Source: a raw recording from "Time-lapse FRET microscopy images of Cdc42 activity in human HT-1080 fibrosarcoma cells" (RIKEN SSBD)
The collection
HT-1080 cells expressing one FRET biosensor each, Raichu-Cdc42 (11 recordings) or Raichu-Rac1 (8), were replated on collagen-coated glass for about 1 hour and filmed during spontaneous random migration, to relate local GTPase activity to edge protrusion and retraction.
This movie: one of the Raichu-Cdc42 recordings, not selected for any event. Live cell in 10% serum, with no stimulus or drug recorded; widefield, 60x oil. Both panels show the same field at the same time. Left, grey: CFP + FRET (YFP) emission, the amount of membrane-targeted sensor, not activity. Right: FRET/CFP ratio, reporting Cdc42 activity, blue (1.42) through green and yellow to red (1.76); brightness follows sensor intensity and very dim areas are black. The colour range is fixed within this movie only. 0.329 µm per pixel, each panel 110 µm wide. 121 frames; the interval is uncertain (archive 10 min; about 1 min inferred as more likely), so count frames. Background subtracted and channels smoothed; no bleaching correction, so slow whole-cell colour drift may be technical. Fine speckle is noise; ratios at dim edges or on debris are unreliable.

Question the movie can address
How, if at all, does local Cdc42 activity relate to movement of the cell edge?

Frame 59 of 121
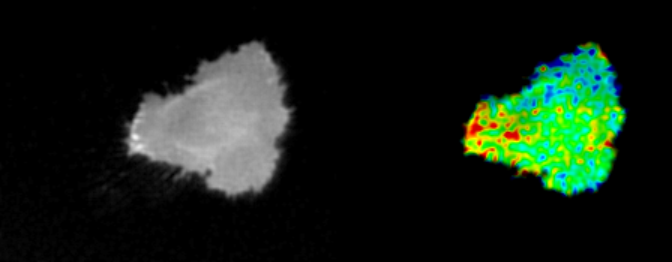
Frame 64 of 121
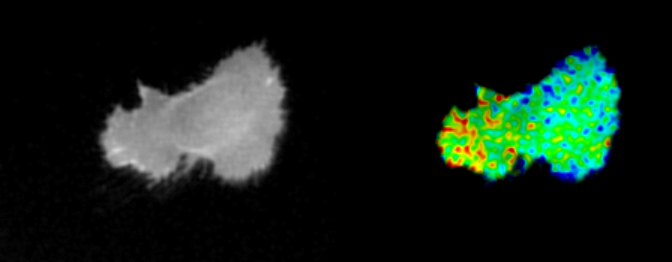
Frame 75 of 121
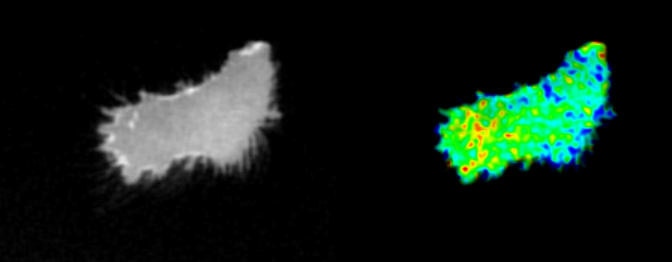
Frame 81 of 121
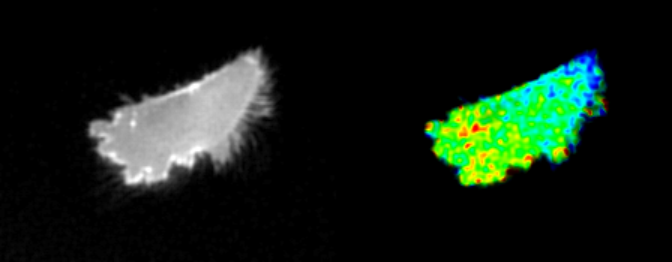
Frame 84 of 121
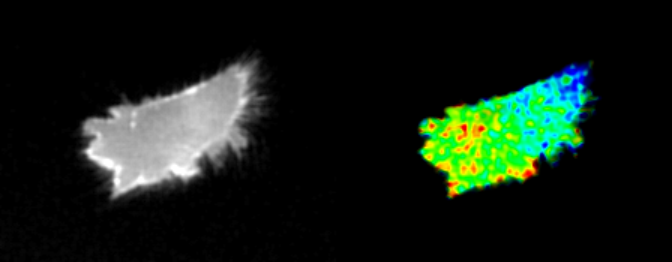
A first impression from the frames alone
Sensor-rich puncta stay nearly fixed on the substrate for about 17-20 frames while the cell moves over them. Seen: a small bright sensor spot in the old front keeps nearly the same place as that end withdraws. Later a spot or pair in the leading lobe stays put from about frame 66 to 86 while the margin moves around it. The second site is close to where the tip ruffled at about frames 59-62, and its neighbourhood is among the strongest interior Cdc42 patches. The puncta in the old front sit in a low-ratio region, so sensor brightness alone does not produce a high ratio. Neither site shows a comparable spot when the cell covers it early on, which argues against a camera defect. Established: HT-1080 cells can form invadopodia, which depend on Cdc42 and N-WASP. Inference: the puncta could be invadopodium-like or adhesion-linked membrane, internalised ruffles left in place, or membrane over debris. The notes do not discuss them.

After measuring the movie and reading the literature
A few membrane dots stay put under cells
In two of four filmed cancer cells, a few small bright dots of membrane sensor held their place for about 12-23 frames while the cell shifted over them; the dots showed no local rise in Cdc42 activity, and what they are cannot be told from these recordings.

The identity of these spots cannot be tested here: there are no adhesion, actin, uptake or degradation markers, and widefield imaging cannot place a spot on the underside of the cell. What can be tested is whether bright spots hold their place, and a few do.

Of 42 interior tracks in four cells, four are validly fixed: three of 12 in this movie, one of 5 in cell11, none of 7 in cell06 and none of 18 in cell08 after two numerical hits proved to be edge ridges. The reader's old-front spot is not among them. It persists over frames 46-67 but drifts inward by about 2 µm.

The strongest case lies in the reversed leading lobe. It was detected in every frame from 66 to 88 and moved less than 1 µm, while the cell centroid shifted about 13 µm relative to it. It became visible a few frames after the edge crossed the site and disappeared in place between frames 86 and 89, still about 6 µm inside. The ground showed no spot when the cell covered it during the first 20 frames. Outside-cell structures showed little drift in 11 of 12 comparisons; the twelfth was unreliable.

One measurement went against a biological story of steady growth. The spot's brightening tracks the rim of the whole cell (r 0.75), so its peak near frame 80 may reflect focus or thickening. Its early rise came before the rim changed, and its loss while the rim stayed bright, so its existence is not explained that way.

No local Cdc42 rise was found at the four spots tested in this movie. Three match random neighbouring sites and the main one is slightly low; an injected rise of 0.10 was seen as about 0.07. The high ratio around the lobe spots is regional. Both channels brighten together, as extra membrane would do.

The best inference is a transient membrane accumulation at a substrate contact, but a ruffle fold or tethered endosome, or membrane over unseen debris, remains open. The nearest opened paper, PMC8756770, reports Cdc42-sensor dots lacking activation in ovarian cancer cells and calls them potential invadopodia. HT-1080 makes invadosomes on collagen fibrils. What is left as new is only the substrate-fixed behaviour with edge history, for four spots in two cells. The source-paper passages read do not discuss it. TIRF with cortactin or TKS5, paxillin and dextran would decide.

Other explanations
1. Invadopodium or precursor specifically (about 12%, a subset of the leading class). For: HT-1080 makes invadosomes on type I collagen fibrils (PMC10709148); lifetimes run minutes to hours (PMC10006204). Against: no local Cdc42 rise, B1 slightly low, though inactive sensor-rich dots are reported. Needs TKS5/cortactin and degradation: cannot be run.
2. Ruffle fold, macropinosome or tethered endosome left behind (about 30%). For: A and the frame 32-43 spot start among ruffles; A drifts inward; B2 and B3 merge with ruffles. Against: B1 moves 0.02 µm/frame for 23 frames with no visible ring or transport. Needs dextran: cannot be run.
3. Membrane over debris, a collagen fibril or the cell's own retraction-fibre residue (about 20%). For: retraction fibres crossed or neighboured the B region at frames 30-47; edge notch at the cell11 site. Against: nothing persistent at the B sites just before re-covering; blank in frames 1-20; B1 vanishes while covered. Non-fluorescent deposits not excluded.
4. Noise, hot pixel, one-channel signal or focus change as the whole effect (about 5% for B1; higher for weak spots): checks.

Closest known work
Nearest opened: PMC8756770 (passages). Control SKOV-3 cells with a Cdc42 FRET sensor show more YFP dots than FRET-ratio dots, read as potential invadopodia with sensor but no Cdc42 activation. Same: sensor-rich dots without activation. Left as new: position fixed on the substrate under a moving HT-1080 cell, with edge history, for 4 spots in 2 cells; no marker identity.
PMC10709148 (passages): HT-1080 on collagen fibrils forms TKS5/cortactin invadosomes with caveolae alternating along fibrils; no Raichu or edge history in what I read.
PMC10006204 (passages): invadopodia last minutes to hours in melanoma.
PMC7487901 (passages): Cdc42 sensor and invadopodia in A549; fixed cells in the passages read.
PMC3157727 (passages): review, lipid rafts and PI(4,5)P2 enriched at invadopodia.
PMC5511353 (passages): N-WASP-controlled clathrin plaques associated with the substrate.
PMC10567576 (abstract only): curved adhesions on matrix fibres.
PMC2573959 (passages): Raichu HT-1080 cells at 1-min intervals, edge analysis; no spots in the passages read.

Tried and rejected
Rejected: camera defect; chance linking; one-channel fluorescence; a local Cdc42 rise of about 0.1 at the spot; a general feature of all cells; focus change as the whole effect for B1. Given up: steady growth of B1 to frame 80 as a biological claim, because the rim brightens too. Could not be run: molecular markers, TIRF, dextran, separate raw CFP and YFP. Not done: nucleus-frame tracking (centroid used, contaminated by shape change).
Processing: Gaussian smoothing and 1.5x enlargement widen spots and blur noise but cannot hold one place for 23 frames; shuffled frames and blank early sites argue against it. There is no time averaging or z-projection described, but widefield sums dorsal and ventral membrane, so overlap can create spots. Smoothing may dilute a smaller ratio rise. One search was refused at the limit.

